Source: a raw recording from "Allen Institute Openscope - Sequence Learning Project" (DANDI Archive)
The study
Head-fixed mice on a running wheel passively watch three 2 s greyscale natural movie clips (A, B, C) while a multi-plane two-photon microscope images four visual cortical areas at two depths each. Random-order sessions come before and after training on the fixed sequence A-B-C. The collection was made to ask whether cortical neurons come to predict a learned sequence, and whether this is common to several areas.

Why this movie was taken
It is one of many recordings, not chosen for its content; a random-order session with five earlier training sessions on record. Awake female mouse 703102, Cux2-CreERT2;Camk2a-tTA;Ai93, lateromedial visual cortex (LM), 259 µm deep, one plane. GCaMP6f in upper-layer excitatory neurons brightens when a cell fires. Left: fluorescence, fixed contrast. Right: same field as dF/F against each pixel's median in this clip, 0% black to +64% white; flickering speckle is noise. Each frame averages 4 raw frames, about 0.42 s apart, for 59.32 s, 5 min into the session, so brief events are blurred. Motion-corrected, smoothed; pixels 1.21 µm. Stimuli change every 2 s: C until 0.8 s, then B or A except grey from 0.8, 20.8, 34.8, 38.8 and 50.8 s and C from 28.8, 40.8 and 54.8 s. Running speed 0 throughout.

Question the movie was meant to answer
Which cells change in fluorescence, when, and is there any relation to the clips or grey screen?

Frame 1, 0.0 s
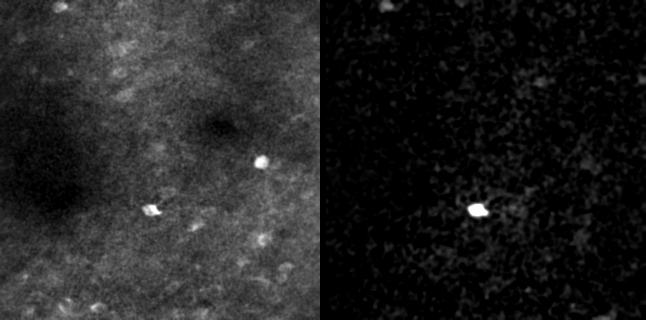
The tissue is lateromedial visual cortex, a higher area that in mice receives much of its visual drive from V1. The labelled cells are excitatory neurons of the upper layers, packed among dendrites and axons whose GCaMP6f makes the diffuse glow between somata; the large dark patches are probably shadows of blood vessels. When a neuron spikes, calcium enters through voltage-gated channels and GCaMP6f brightens within tens to hundreds of milliseconds, then fades as calcium is cleared, so each signal outlasts its spikes. Upper-layer excitatory cells generally fire sparsely and selectively. The experiment asks whether particular cells follow clips A, B, C or grey in this stationary mouse, here with clips in random order after sequence training.

Clip C is on screen now, and activity is sparse. One neuron below the centre of the field is far above its own median, so it has probably just fired a burst; a faint strand leaving it may be a dendrite. A cell at the upper-left edge is weakly raised. The brightest cell on the right shows almost no dF/F, so it is at its usual level: strong indicator expression or sustained high calcium are both possible. One frame cannot tie the active neuron to clip C, since its rise may predate the movie.

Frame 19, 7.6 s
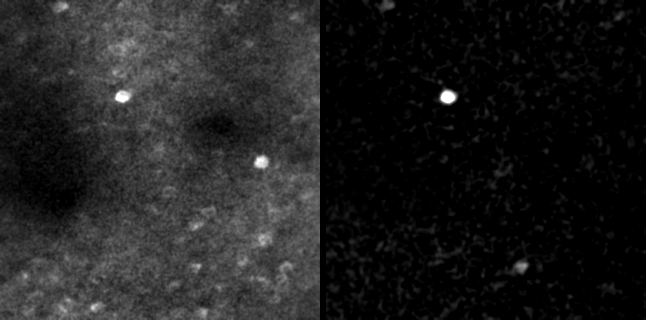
Activity passes between single neurons, opening with a strong burst in the persistently bright right-hand cell. At 0.8 s, as clip C gives way to grey, its soma is about 50% above its median and much of its dendritic arbor lights up for a single frame. Back-propagating spikes probably carried calcium entry into the branches. The branches are dark by 1.3 s while the soma dims slowly, rises again from 2.5 to 3.8 s and nears its median by about 5.8 s, so this high-baseline cell still fires. The burst coincides with the clip change too closely for grey onset to explain it. The neuron below the centre, already at the ceiling at 0 s, fades from 1.7 s and is at baseline by 3.8 s.

During grey, the upper-left edge cell climbs to the ceiling, with branching dendrites lit at 2.5 and 2.9 s and dark by 3.4 s while its soma stays bright, consistent with faster clearance from thin processes with a high surface-to-volume ratio.

A lower-left cell is near the ceiling at 5.0 s. An upper-left-of-centre neuron starts to rise at 6.7 s, just before a clip change, and is at the ceiling with short proximal dendrites by 7.2 s, so the new clip did not start it. Single occurrences cannot separate tuning from spontaneous firing.

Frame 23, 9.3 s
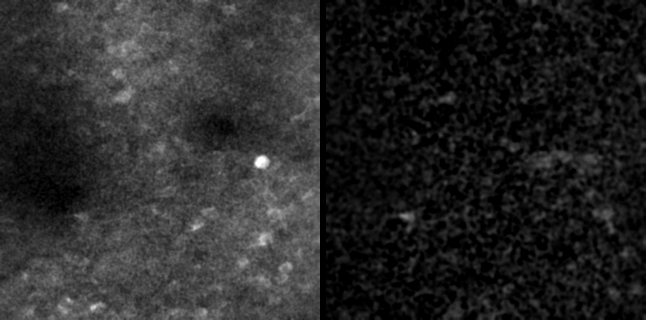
The upper-left-of-centre neuron stops firing, and no other soma takes over with comparable strength. It stays strongly raised through 8.4 s, within the 6.8–8.8 s A-or-B clip, then collapses almost to its median by 8.8 s. GCaMP6f decays over hundreds of milliseconds, so staying bright this long suggests repeated spikes rather than one brief burst. The steep fall suggests that spiking had stopped by about 8.4 s, though the dF/F ceiling hides any earlier decline. The end lies near the clip change, but one pass cannot show that the stimulus caused it. A weaker lower-right cell, raised at 7.6 s, is back near baseline by 8.0 s.

At 9.3 s, 0.5 s into the clip that began at 8.8 s, faint signal spreads across the tissue, with a thin neurite at the right edge. Weak activity in the felt of axons and dendrites between the somata is the likelier source, because the resting somata as a group hardly change their contrast and the field does not shift sideways. A small depth shift is not excluded, and a single occurrence cannot show a response to the new clip.

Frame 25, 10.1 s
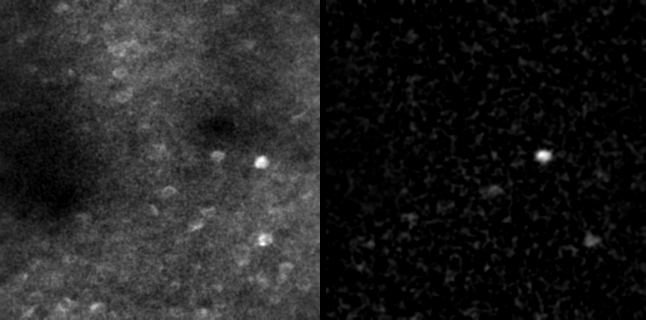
A new neuron is recruited during the A-or-B clip, keeping activity concentrated in single cells. This soma, about 50 µm to the left of the persistently bright right-hand cell, is near its median at 9.3 s, strongly raised by 9.7 s and still bright at 10.1 s. It has probably fired a burst, and may still be firing, since GCaMP6f decay alone could carry much of the signal over 0.4 s. The bright cell barely changes, which argues against focus shift as the main cause. The rise comes about 0.5–0.9 s after the clip change at 8.8 s, so it could follow particular movie content rather than the onset, but spontaneous firing fits equally well.

A cell near the field centre is weakly raised from 9.7 s and a lower-right one at 10.1 s, while a lower-left one fades. These small changes may be partly movement. The widespread faint signal weakens at 9.7 s and has gone by 10.1 s, which fits brief neuropil activity early in the clip; a depth shift is possible but less well supported.

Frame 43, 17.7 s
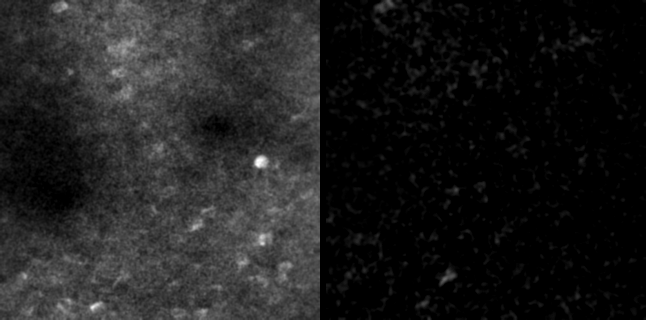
Activity goes almost silent from about 11 to 14 s, then returns as a run of separate neurons spanning a change from clip A to clip B at 14.8 s. Late in A, one lower-right neuron fires at 14.3 s and a second nears the dF/F ceiling at 14.7 s; the second then dims through 15.1 and 15.6 s, so it is clearing calcium rather than responding to B.

Under B, the neuron to the left of the persistently bright right-hand cell begins to rise at 15.1 s and peaks at 15.6 s, 0.8 s into the clip. Its first burst, at 9.7 s, also came 0.9 s into B. The matching phase hints at drive from particular content of that clip, though two episodes cannot establish it.

A bottom-edge neuron on the left is modestly raised at 15.1 s, at the ceiling from 15.6 to 16.4 s, and fading into the next clip. Holding the ceiling that long suggests sustained spiking within B, followed by calcium clearance. Another neuron above it flares at 16.0 s. Faint tissue-wide signal also builds from 15.1 to 16.0 s. Shared visual drive could produce this overlap, but coincidence is still possible.

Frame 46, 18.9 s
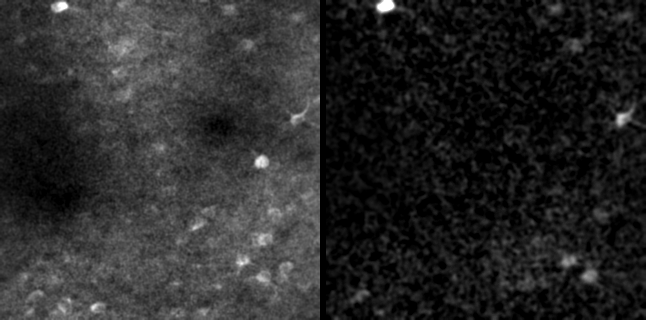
The upper-left edge neuron begins a second strong calcium rise: near its median at 18.1 s, clearly raised at 18.5 s and at the dF/F ceiling by 18.9 s. This progressive climb probably reflects accumulating spikes. It starts within the 16.8–18.8 s A-or-B clip, before the change at 18.8 s, so this cell is not active only during grey, when it flared earlier. Late clip content or spontaneous firing could drive it.

At 18.9 s a right-edge neuron and its branching processes appear abruptly, while two lower-right somata and several fainter cells brighten together. Spikes invading dendrites could light up the right-edge cell, but faint signal also rises across the tissue and several somata look sharper, as in the 9.3 s episode with its right-edge neurite. A depth shift bringing these cells into focus is therefore at least as likely. With the new clip only about 0.1 s old, a response to its onset would barely have had time to develop.

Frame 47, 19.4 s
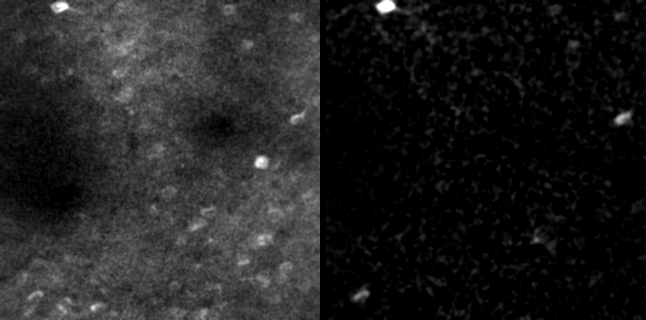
The upper-left edge neuron keeps its calcium high across the clip change, still at the dF/F ceiling 0.6 s into the A-or-B clip that began at 18.8 s. A faint process now leads away from its soma, probably a dendrite carrying calcium from back-propagating spikes. Since the rise began under the previous clip, the new clip did not start it.

The two lower-right somata drop to near their medians within one frame, as the faint tissue-wide signal also fades. That shared, rapid loss favours a brief depth shift, though fast decay after a few spikes is possible. The right-edge neuron stays clearly raised after that signal has gone, so its soma probably did fire, and the earlier depth-shift reading now looks less complete for this cell. Its thin branches have dimmed, through quicker clearance or leaving focus.

A lower-left soma, weakly raised at 18.9 s, is brighter now, suggesting added spikes early in this clip, without showing that the clip drove them.

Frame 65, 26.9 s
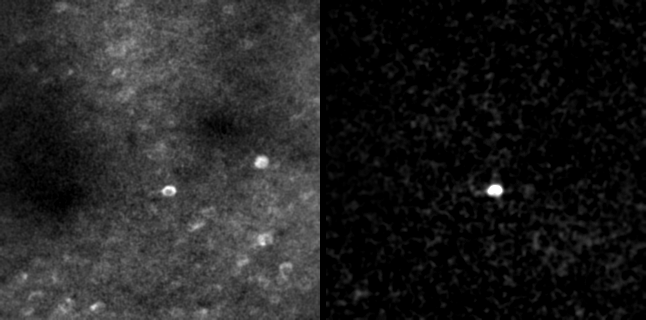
The network keeps passing activity between single neurons, and grey does not silence it. The upper-left edge and right-edge neurons have cleared most of their calcium by 20.6 s, before grey begins at 20.8 s, while a lower-left cell fires and fades at 19.8–20.6 s.

During grey, the upper-left edge cell is weakly raised again from 21.0 s, and a neuron just below the one that fired at 9.7 and 15.6 s jumps well above its median at 21.5 s and decays over the next second. A lower-right neuron is already raised at 22.3 s and at the ceiling by 22.7 s, with dendrites lit around its soma, probably by back-propagating spikes. Its burst therefore began in grey. At 23.1 s, 0.3 s into clip A, only the fading soma remains, so the movie onset did not evoke it.

After near silence around 24.4 s, a lower-left-edge cell rises at 25.2 s, 0.4 s into B, and its neighbour at 26.1–26.5 s. A neuron just below the centre starts to rise at 26.5 s, before the change to A at 26.8 s, and is at the ceiling at 26.9 s, its nucleus dark inside calcium-bright cytoplasm. It lies about 30 µm from the cell active at the start, so it is a different neuron.

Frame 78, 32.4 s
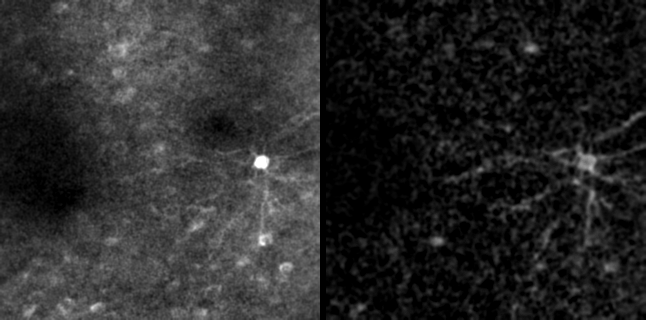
The persistently bright right-hand neuron fires another arbor-wide burst, near its median at 32.0 s but with its soma and radiating dendrites raised by 32.4 s, as at 0.8 s. Calcium entry along much of the arbor suggests back-propagating spikes, perhaps aided by dendritic spikes. A depth shift would not readily make soma and branches brighten together. Two such events show that its resting brightness does not mean it is unresponsive. This one comes late in the B clip that began at 30.8 s, the first at the change from C to grey, so the two share no clear stimulus.

The neuron below the centre clears its calcium from 27.3 to 29.4 s, mostly before C starts at 28.8 s, and is not re-excited by C. At 27.3 s, 0.5 s into A, an upper-right neuron and one at the right edge reach the ceiling together and mostly fade by 27.7 s. Simultaneous onset fits shared drive, but they do not repeat it under C.

Several lower-left somata rise modestly at 29.4 s, 0.6 s into C. Under B, a lower-left-edge cell rises at 31.1 s, 0.3 s after clip onset, much as it did 0.4 s into B at 25.2 s, and another neuron fires briefly at 32.0 s. These are too few repeats to establish tuning.

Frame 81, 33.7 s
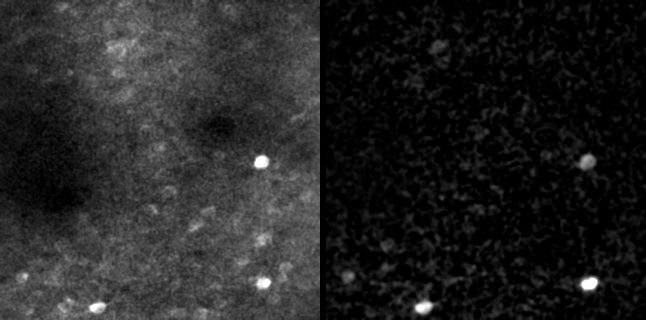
The burst in the persistently bright right-hand neuron winds down, and activity passes to two lower neurons. Its dendrites are lit at 32.4 and partly at 32.8 s, nearly gone by 33.2 s and dark by 33.7 s, while its soma peaks around 32.8 s and fades more slowly. Thin processes probably clear calcium faster, whereas the soma's larger volume, and perhaps calcium or indicator in its nucleus, prolongs the signal. Since the burst began before the clip change at 32.8 s, the new A-or-B clip did not start it.

A neuron just below the centre rises only briefly at 32.8 s, suggesting few spikes. A lower-right neuron then goes from near its median to the dF/F ceiling by 33.2 s, within about 0.4 s of clip onset, and stays there at 33.7 s, when a bottom-edge neuron on the left joins it. This staggered recruitment could follow different movie content, but independent spontaneous bursts remain possible.

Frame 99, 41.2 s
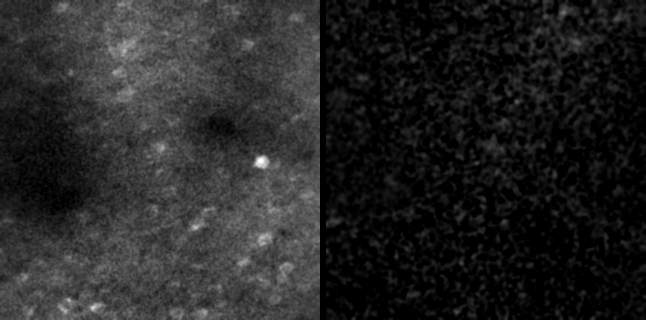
The local bursts run down and activity thins out across two grey periods and the B clip between them, interrupted by two strong bursts in one upper-left neuron. That neuron reaches the ceiling at 34.1 s, 1.3 s into B, and is quiet by 34.9 s. It fires again at 39.1 s, 0.3 s into the second grey, and is fading by 39.5 s. Firing once under a movie and once under grey, it shows no tie to either. The lower-right neuron falls from the ceiling to near baseline by 34.9 s. The persistently bright right-hand neuron reaches its median by 36.2 s, over 3 s after its peak. Its evenly filled soma suggests indicator in the nucleus, which in other neurons accompanies slow decay (PMC9699699), but residual spiking is possible.

During the first grey, a tiny spot at the upper-left edge is lit from 35.3 to 36.6 s, possibly a neurite or the edge of the soma there. The bottom-edge neuron rises at 36.6 s, just before B begins, so B did not start it, and again at 39.1 s.

Weak diffuse signal appears at 37.4 s, 0.6 s into B, and 41.2 s, 0.4 s into C, with a smaller rise late in the first grey. No strong soma accompanies it at either clip onset, so visually driven neuropil is plausible, though not exclusive to movies. At 41.2 s, C has recruited no clear soma.

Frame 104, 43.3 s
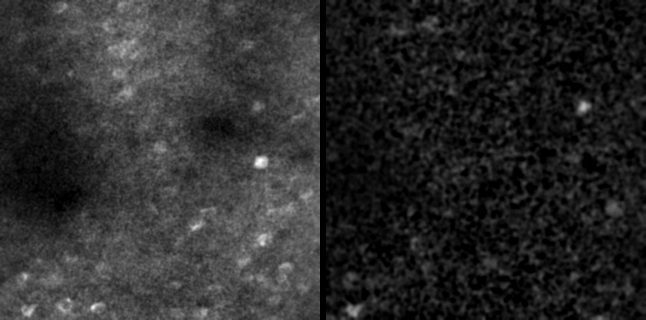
The population stays nearly silent through clip C, then single neurons become active around the change to A or B at 42.8 s. Through 42.5 s, C recruits no strong soma, only a weak patch below the centre and a small lower-right-edge spot. A neuron above the persistently bright right-hand cell jumps from its median at 42.5 s to the dF/F ceiling at 42.9 s, then dims clearly by 43.3 s, suggesting a short burst followed by calcium clearance. The new clip is only about 0.1 s old at 42.9 s, so late C content, the onset or spontaneous firing could be responsible.

A weaker lower-right neuron rises alongside it, with a faint process that may be a dendrite; a lower-left-edge neuron follows at 43.3 s.

Diffuse signal fades during C and returns at 43.3 s, 0.5 s into the new clip. This recurring timing modestly strengthens the case for visually driven neuropil, but sharper lower-left somata keep depth shift possible.

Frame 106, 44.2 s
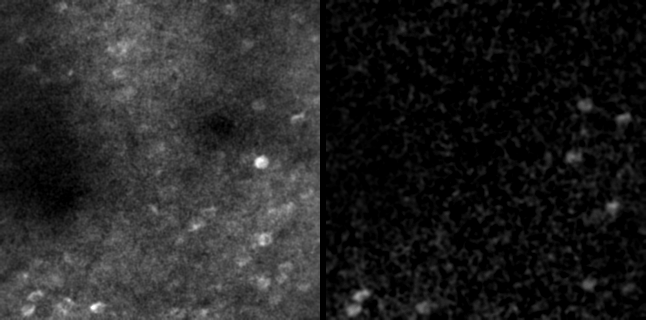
Two neurons join in the second half of the clip B that began at 42.8 s, keeping activity scattered. The right-edge neuron and a thin branch light up by 43.8 s. By 44.2 s the branch has faded while the soma stays moderately raised. This repeats its behaviour at 18.9–19.4 s, probably back-propagating spikes followed by faster dendritic clearance, though focus may help reveal the branch. Its two onsets fall at different clip phases and under different clips.

A neuron immediately left of the persistently bright cell also rises by 43.8 s and is fading at 44.2 s. It is not the cell that fired at 9.7 and 15.6 s, which lies a further 35 µm away, so it cannot count as a repeat of that response. It was weakly active at 30.3 s under C, which argues against a response to B alone. The neuron above the bright cell continues clearing calcium.

The lower-left-edge neuron noted at 43.3 s dims sharply at 43.8 s and returns with its neighbour at 44.2 s, when many resting somata also gain contrast, so focus probably contributes. Its rise at 43.3 s, 0.5 s into B, still resembles those at 25.2 and 31.1 s, 0.3–0.4 s into B, which makes real firing likely too. The diffuse signal, still strong at 43.8 s, has largely faded by 44.2 s.

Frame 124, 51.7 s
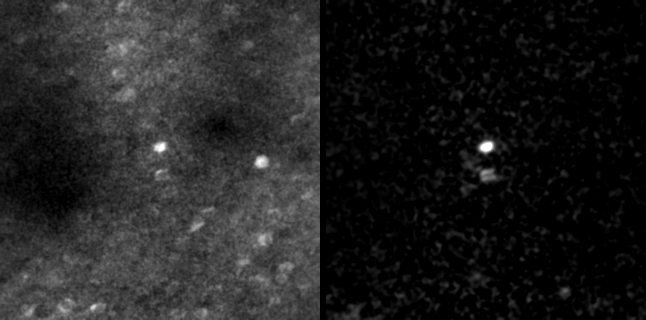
Firing stays sparse and passes between single neurons through three movie clips, B, A and B, with the field-centre neuron the most persistent. The right-hand group has mostly returned to its medians by 45.4 s, but the right-edge neuron fires again at 45.9 s, 1.1 s into B, matching its 43.8 s event 1.0 s into the previous B. The inner of the lower-left pair is bright at 45.4 s while the edge cell is faint, so these two neurons are not simply moving in focus together.

The centre neuron is moderately raised at 45.4 s, 0.6 s into B, and fades, with a weak return at 46.7 s beside a small neighbour. The field is almost silent from 47.6 to 48.4 s. A top-edge neuron is already raised at 48.8 s, as A gives way to B, and at the ceiling by 49.2 s, so its rise began too early to be a response to the new clip.

The centre neuron then fires strongly at 49.6 s, 0.8 s into B, falls close to its median by 50.5 s, and is back at the ceiling at 50.9 s, only 0.1 s into grey. It stays there through 51.7 s, when a cell just below it rises, its darker middle probably the nucleus. That second burst must have begun around the end of B, so grey onset did not start it. Shared input to the two neighbours is possible, but so is coincidence.

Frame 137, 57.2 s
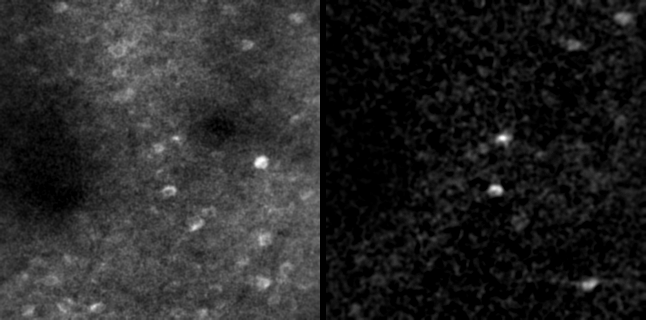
The centre neuron clears most of its calcium under grey and then fires two separate bursts under B. It is faint at 52.6–53.0 s, raised at 53.4 s, 0.6 s into B, and back near its median by 54.3 s. It then jumps to the dF/F ceiling at 54.7 s, just before C begins, and clears its calcium through C. This early-then-late pair repeats its 49.6 and 50.9 s bursts under the previous B almost frame for frame, so drive from B is plausible, although the late bursts spill into grey or C.

A lower-right neuron rises at 52.2 s and reaches the ceiling at 52.6 s with a faint process, before grey ends, so the new clip did not trigger it; it is quiet by 54.3 s. A right-side neuron fires in a single frame at 54.3 s. A ring-shaped cell below the centre, probably the one that fired at 26.9 s, begins rising by 54.7 s, before C, strengthens by 55.5 s, fades, and returns at 57.2 s under A, arguing against exclusive C tuning. An upper-right-corner neuron stays raised across both C and A.

At 57.2 s, 0.4 s into A, a small neighbour of the centre neuron and another lower-right cell brighten with diffuse signal that had already risen by 56.8 s, before A could act. Resting somata also gain contrast, so a depth shift probably contributes.

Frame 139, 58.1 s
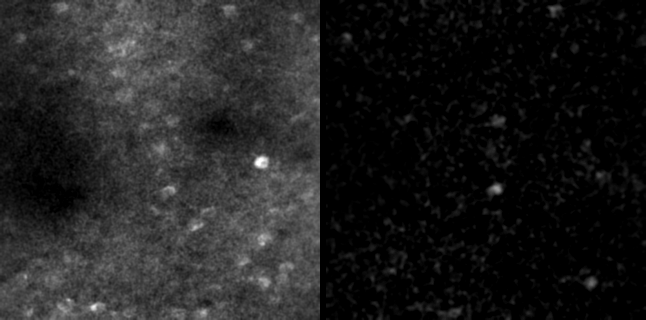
Two neurons peak together early in the A-or-B clip and then fall quickly. The ring-shaped cell below the centre and the lower-right neuron, both already raised at 57.2 s, reach the dF/F ceiling by 57.6 s, 0.8 s after clip onset, so each probably added spikes. By 58.1 s both are only modestly raised, while the clip is still on. Short bursts followed by calcium clearance would fit, and shared drive from early movie content is possible. However, other somata change sharpness and faint new patches appear near the centre at 58.1 s, so a depth shift may exaggerate the joint drop.

The centre neuron's small neighbour nearly vanishes by 57.6 s along with the diffuse signal. Few spikes or loss of focus could explain this; its brightening at 57.2 s is therefore weaker evidence of firing than the sustained rises in the other two cells. The upper-right-corner neuron, raised across two clips, finally fades by 58.1 s.

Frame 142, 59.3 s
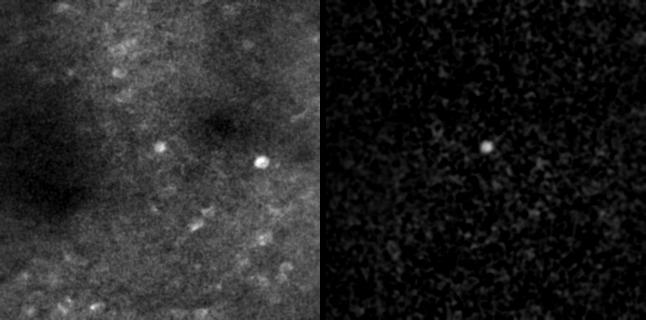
Activity moves from the ring-shaped cell below the centre to the field-centre neuron that fired repeatedly from 45.4 s. The lower-right neuron is near its median by 58.5 s. The ring-shaped cell stays raised around its dark nucleus until then and is almost quiet by 58.9 s, so the two cells' calcium falls separately, which weakens the idea that a depth shift caused their joint drop.

The centre neuron is raised by 58.9 s, 0.1 s into B, and brighter at 59.3 s, suggesting accumulating spikes. The rise may have begun under the previous clip; sharper focus could add to it but would not readily lift one cell alone. The cell was also active 0.6–0.8 s into each of the three previous B clips, at 45.4, 49.6 and 53.4 s, which suggests a relation to B. Against this, none of the earlier B clips drove it clearly, and its late bursts carried on into grey and C. Slow excitability with chance timing is still possible.

Diffuse signal returns at 59.3 s, 0.5 s into B, as it did early in most other B clips. Overall, firing is sparse, with hints of a preference for B but no cell shown to be clip-selective.

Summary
Excitatory upper-layer neurons in LM spike, calcium enters, and GCaMP6f brightens and then fades as calcium is cleared. Here activity stays sparse and passes between individual cells, with no strong population-wide event. The persistently bright right-hand neuron twice lights its radiating dendrites, at 0.8 and 32.4 s; each time the branches darken within about a second while the soma clears over several. A neuron below the centre is active at 0 s and quiet by 3.8 s. An upper-left edge cell flares in the first grey period, lighting its dendrites at 2.5 s, and again at 18.5–19.4 s. Scattered single-cell bursts follow, including a bottom-edge cell at 15.6–16.4 s, a lower-right cell with lit dendrites at 22.7 s in grey, a ring-shaped cell at 26.9 s, distinct from the one at 0 s, and an upper-left cell at 34.1 and again at 39.1 s in grey. The field is nearly silent at 11–14 and 40–42.5 s, though in this mouse line one or two spikes are usually missed in large-field imaging (PMC8060029). A centre neuron fires at 45.4, 49.6, 50.9–51.7, 53.4, 54.7 and 58.9–59.3 s. The mouse stays stationary, so running cannot explain these changes.

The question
Partly. The movie shows clearly which cells change and when. Strong firing occurs under A, B and grey, and several rises start before a clip change (6.7, 18.5, 22.3, 26.5, 54.7 s), so most bursts are not responses to the new stimulus. C recruits few strong somata.

The session log separates A from B, and the clearest relation is to B. Faint tissue-wide signal rises about 0.3–0.9 s after 11 of 12 B onsets, by about 3% on average, more than at any shifted alignment, and also after all three C onsets, more weakly, but after only half of the ten A onsets. A few cells also favour B: one left of the bright cell at 9.7 and 15.6 s, a lower-left-edge cell 0.3–0.6 s into four B clips, and the centre neuron 0.6–0.8 s into three successive ones. These are picked out of many cells, and most B clips fail to drive each of them. In a recording of the same field a day later, the cell at the centre neuron's place fired under C and grey but not B, and the diffuse B response was not clear. No cell is shown to be selective, and learned prediction cannot be tested.

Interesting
First, the right-hand neuron is persistently bright, with an evenly filled soma, yet lights its visible arbor twice, under unrelated stimuli. It may hold indicator in its nucleus, a state linked elsewhere to weaker and slower responses (PMC9699699). The bursts are probable, the nuclear filling a guess. Targeted patch recording and a nuclear stain would test it.

Second, the diffuse B-linked signal could be visually driven axons and dendrites. It scales with tissue brightness and tracks somatic contrast only weakly, which argues against stray screen light or a depth shift as the whole cause, but single episodes (18.9, 57.2 s) do show sharpening. Confidence is moderate for the timing in this minute, low for the cause. Averaging neuropil over the session's many onsets, against depth motion estimated from a z-stack, would separate these.

Third, the centre neuron fires repeatedly from 45.4 s, twice with an early-then-late pair around one B clip, after little response to earlier B clips. This could be raised excitability, a state change, late-emerging drive or chance. Confidence that it fired is high, in any explanation low. Its full-session trace, aligned to A, B, C, grey and pupil size, would test this.

